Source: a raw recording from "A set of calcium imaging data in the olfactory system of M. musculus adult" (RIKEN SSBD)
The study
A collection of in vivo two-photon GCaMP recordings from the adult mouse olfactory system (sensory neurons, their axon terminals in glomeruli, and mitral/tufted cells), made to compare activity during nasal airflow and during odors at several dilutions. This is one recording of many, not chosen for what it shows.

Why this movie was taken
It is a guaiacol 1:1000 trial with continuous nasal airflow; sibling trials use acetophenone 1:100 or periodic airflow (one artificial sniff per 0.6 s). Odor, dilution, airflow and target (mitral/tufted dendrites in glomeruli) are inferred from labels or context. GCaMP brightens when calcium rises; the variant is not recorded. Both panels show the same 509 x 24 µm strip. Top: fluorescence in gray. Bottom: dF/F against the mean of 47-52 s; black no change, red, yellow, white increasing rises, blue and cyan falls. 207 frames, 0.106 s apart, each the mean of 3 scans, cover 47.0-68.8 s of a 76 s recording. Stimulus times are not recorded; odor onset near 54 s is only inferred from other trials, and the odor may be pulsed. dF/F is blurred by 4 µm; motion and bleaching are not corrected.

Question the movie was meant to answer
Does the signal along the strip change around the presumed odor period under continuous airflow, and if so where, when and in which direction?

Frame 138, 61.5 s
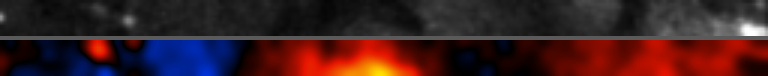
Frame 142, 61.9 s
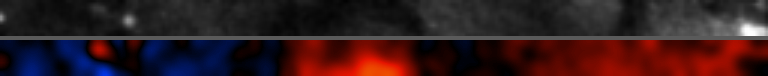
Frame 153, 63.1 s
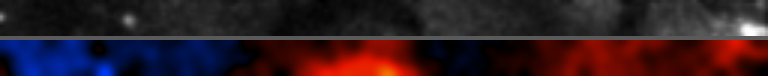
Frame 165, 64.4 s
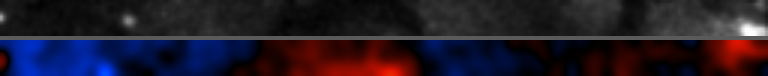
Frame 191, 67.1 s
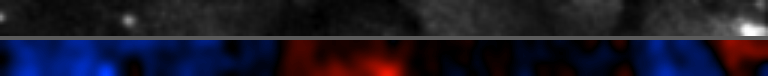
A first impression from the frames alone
The deficit after the train deepens over seconds and then persists, in a patch that never ran down during the train. Seen: calcium reaches baseline by 61.3-61.5 s, is about 5% low at 61.9 s, 12% low at 63.1 s and 13-15% low at 64.4 s, and is still about 11% low at the end. From the notes: it repeats with guaiacol and is absent after acetophenone despite equal bursts, which argues against bleaching. Established: after-hyperpolarization and GABA-mediated inhibition can lower calcium, and blood absorption or vessel dilation after activity can also dim fluorescence over seconds. Inference: an odor-specific slow suppression, perhaps from other guaiacol-driven glomeruli, is more likely than an intrinsic after-effect of bursting, because equal bursts with acetophenone do not produce it.

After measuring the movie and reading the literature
Calcium dips below baseline after odor bursts
After a train of strong odor responses stops, calcium in one patch of mouse olfactory bulb dendrites sinks below its resting level for several seconds and then slowly climbs back; it does so across the whole patch after guaiacol and, more briefly, in part of the patch after acetophenone.

The dendritic patch at the left end of the strip answers guaiacol with about ten calcium bursts, and when they stop its calcium falls through baseline and keeps falling. Decoded from the dF/F colours it is near zero at 61.2 s, -8% at 61.9 s, -13% at 63.1 s and lowest, -14.8%, at 64.5 s, against frame noise of 1.7%. All five segments of the patch dip, in both guaiacol continuous trials. It is already recovering, to about -9%, when the clip ends.

Two things go against the first reading. Acetophenone with near-equal bursts also leaves a dip: it is present in two of the five segments, as deep (-13.5%) at the outer end, earlier and gone by 68 s; three segments show none. The whole-patch average hides it beside a bright body whose calcium decays slowly. And the deficit does not simply persist. What survives is a difference between odors in extent, timing and duration, from two trials against one.

My own first thought, that strongly driven glomeruli generally undershoot, also fails as a rule: 6 of 12 driven patch-movies dip, and the strongest guaiacol patch never does. So I claim it for this patch only.

An optical fault is unlikely to explain the nadir. Shifts are small, and a bright spot beside the patch, minus its surround, is unchanged at 63-65 s (+1.0 and -0.5%). It dims by up to about 5% in other windows, so a share of the late deficit could be haemodynamic or focal. A calcium-blind channel is missing.

With periodic airflow the mean does not dip (0 of 2). In the guaiacol periodic trial the between-sniff floor falls from -6 to -13% while sniff maxima rise from +5 to +27%; after acetophenone the floor rises instead. The guaiacol case suggests a lowered floor without broad silencing, but residual odor is uncontrolled.

The best reading, about even odds, is a local undershoot after the patch's own activity, with odor-dependent duration. Loss of tonic sensory drive, after-hyperpolarization and intraglomerular inhibition are not separable. Suppression from other glomeruli remains possible, but its main argument, absence after acetophenone, holds only in part.

Basal glomerular calcium depends on airflow and sensory firing (PMC13116878), and M/T suppression usually follows reduced glutamate input (PMC8059884). Odor-specific suppression of responding glomeruli after offset, lasting seconds, is already reported in mouse M/T dendrites (PMC13066794). The source paper could not be read; its identity as Iwata et al. 2017 is inferred. What is left as new is small: two recovery times in one patch.

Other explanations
1. Odor-specific suppression from other guaiacol-driven glomeruli (the first reader's choice), about 22%. For: dip longer and wider after guaiacol with equal bursts; 3 of 5 segments show none after acetophenone; x 272-415 is far more active after guaiacol and stays elevated. Against: 2 of 5 segments do dip after acetophenone, at x 10-40 as deeply; little-driven x 145-230 shows only -1 to -5% at 63-68 s after guaiacol; sniff responses in the patch are enlarged in 63. Not excluded. 
2. Blood absorption or vessel dilation, about 13%. For: seconds time scale; the reference spot dims by up to about 5% in some windows. Against: spot minus surround is unchanged at the nadir (+1.0 and -0.5%), and equal bursts should give equal haemodynamics. In 63 sniff maxima rise while minima fall, which a uniform dimming cannot give alone. One spot outside the patch cannot exclude dimming inside it. 
3. Focus or motion, about 7%: shifts are under about 0.4 px, but there is no axial stack, and the spot-minus-surround values in 63 (-5 to -10%) are unexplained (the surround itself changes there). 
4. GCaMP or calcium-extrusion after-effect, about 5%: would not by itself differ between odors at equal signal. 
5. Bleaching, about 3%: the dip recovers and is smaller after equal acetophenone bursts.

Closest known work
NEAREST, PMC13066794 (opened in passages), iScience 2026: two-photon imaging of M/T dendrites in mouse glomeruli; ON and OFF responses are anticorrelated (median angle 123.8 degrees), attributed to suppression of ON-responding units, with odor-specific patterns lasting seconds and, for repeated odors, the whole intertrial interval. Same: recording site, post-odor suppression, odor specificity, acetophenone in the panel. Different: population vectors; in the passages read, no continuous airflow, no single-patch kinetics, no guaiacol. LEFT AS NEW: only the different time course of the dip in one patch after near-equal bursts by two odors (2 trials against 1). It cites Patterson et al. 2013 (odor afterimage; not opened, not found). 
PMC8059884 (opened): M/T calcium suppression usually accompanies reduced glutamate drive, with little evidence for lateral suppression; measured around the odor, not as a later dip. 
PMC13116878 (opened): basal glomerular calcium depends on airflow and sensory-neuron firing, so there is a floor to lose; no post-odor dip in the passages read. 
PMC8474650 (keyword search only): nothing matching. PMC8275716 (keyword passages): M/T calcium excitatory and inhibitory responses, nothing specific. 
PMC4463813 (abstract only): mitral after-hyperpolarization. PMC4585128 (abstract only): habituation and peripheral input.

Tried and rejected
Whole-patch averaging gave about 0% after acetophenone; this average hides a dip at x 8-56 beside a slowly decaying bright body at about x 95. That the decay masks a dip in the inner segments too is possible but not shown. A general rule 'driven patches undershoot' was counted and rejected (6 of 12 patch-movies), as was a strip-wide relation of drive to dip in the continuous movies; the 0.81 in movie 63 is ignored because it is dominated by a separate change at x 630-730. Exponential-plus-deficit fits had strongly correlated parameters and their time constants are not used. Could averaging or excerpting have made the result? Three-scan means cannot make a seconds-long dip; the 4 µm blur can mix about 6 px at the patch edge but not x 10-40; the excerpt ends at 68.8 s, so full recovery is unseen; the color scale understates size, since offset is not subtracted. The 47-52 s baseline is flat in this patch to about 1-2% per second-block. A check failed on a syntax error; the end of a check's output was cut and rerun as a check.

